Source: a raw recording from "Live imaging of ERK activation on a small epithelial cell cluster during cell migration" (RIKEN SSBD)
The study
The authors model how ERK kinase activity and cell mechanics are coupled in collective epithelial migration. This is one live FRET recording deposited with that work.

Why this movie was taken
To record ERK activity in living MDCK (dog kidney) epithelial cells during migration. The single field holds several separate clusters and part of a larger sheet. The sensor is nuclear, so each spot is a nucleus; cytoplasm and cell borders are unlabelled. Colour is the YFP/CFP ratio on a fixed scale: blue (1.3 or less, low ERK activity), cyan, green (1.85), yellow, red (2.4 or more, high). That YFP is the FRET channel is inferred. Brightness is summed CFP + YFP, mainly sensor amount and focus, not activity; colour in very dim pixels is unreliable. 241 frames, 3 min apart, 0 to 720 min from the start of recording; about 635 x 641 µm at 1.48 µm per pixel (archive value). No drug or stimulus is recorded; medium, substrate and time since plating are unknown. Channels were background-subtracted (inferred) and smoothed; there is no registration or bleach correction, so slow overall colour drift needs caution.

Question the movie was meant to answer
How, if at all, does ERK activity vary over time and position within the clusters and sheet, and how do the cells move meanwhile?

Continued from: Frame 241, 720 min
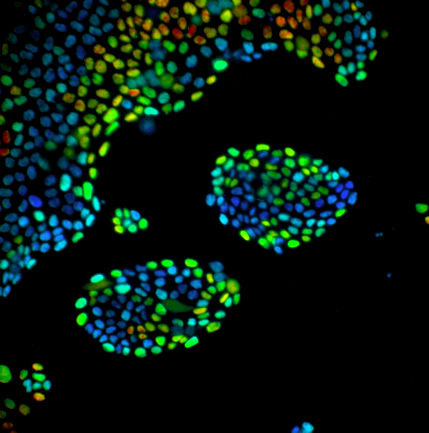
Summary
MDCK cells behave as a coupled excitable tissue: a cell's ERK rises, neighbours often follow, and it then switches off, probably by negative feedback. Tracked nuclei peak about every 1.5 h. Activity is patchy at 0 min. It crosses the lobe by about 30 min, runs inward from the sheet's concave margin by 78 min, and fills the lower island from both ends around 84-120 min. Fronts usually travel at 2-3 µm/min. Fronts meeting in the lower island at 312-318 min do not clearly pass through each other, and its centre fires again by about 399-417 min. More of the tissue is active from about 360 to 660 min than earlier, and less again by 720 min.

The cells also move. Both islands turn counterclockwise by about 60-80° in twelve hours and the small cluster near the sheet by about 280°, while ERK fronts travel round the island margins mostly clockwise. Cells divide, so visible nuclei rise by about a third. The lower island's area grows by roughly 20-25%, the upper one's by about 5%, and parts of the sheet's margin advance 20-35 µm.

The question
The movie answers most of it. ERK varies in time and place: cells fire repeatedly, and activity is relayed inward, outward and along margins (0-36, 84-120, 312-318 and 546-600 min). Margins often start or carry waves, but no position is permanently high, and separate clusters keep different timing. Some very fast rises may be near-simultaneous firing or two converging fronts.

Movement is slow and organised: islands rotate and the sheet's edge creeps. Across the field, nuclei drift against the local ERK direction at about 0.03 µm/min, a quarter of their speed; shuffling directions removes this. About half of it persists when ERK and motion are compared hours apart, so it largely reflects lasting opposite senses of travel and turning. Moving against ERK waves is known in MDCK sheets [PMC9573968]. Without forces or perturbation, the movie cannot show which drives which.

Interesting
1. Mitotic cells often keep a high ratio, drop abruptly, and leave low daughters that recover in roughly half an hour (429-438, 453-504 and 588-627 min). The sequence is well supported. A widely used nuclear ERK sensor responds to CDK1 in mitosis [PMC8548211], but this recording does not name its sensor. A CDK1-insensitive sensor, with MEK and CDK1 inhibitors, would separate the signals.

2. Waves and islands circulate in opposite senses. I am confident of both directions, not of a causal link; unconfined colonies of another epithelial line also rotate [PMC9943890]. Light-driven ERK waves sent either way round micropatterned islands, with MEK inhibition and traction imaging, would test it.

3. Divisions cluster: about seven cells in the lower island's left half and at least five in the lobe and neck are mitotic around 477-516 min, with more by 603-612 min. ERK pulses might time mitotic entry, but shared cell-cycle age or chance would also cluster divisions. Confidence is low. Cell-cycle reporters with optogenetic ERK pulses, compared against shuffled division times, would test it.

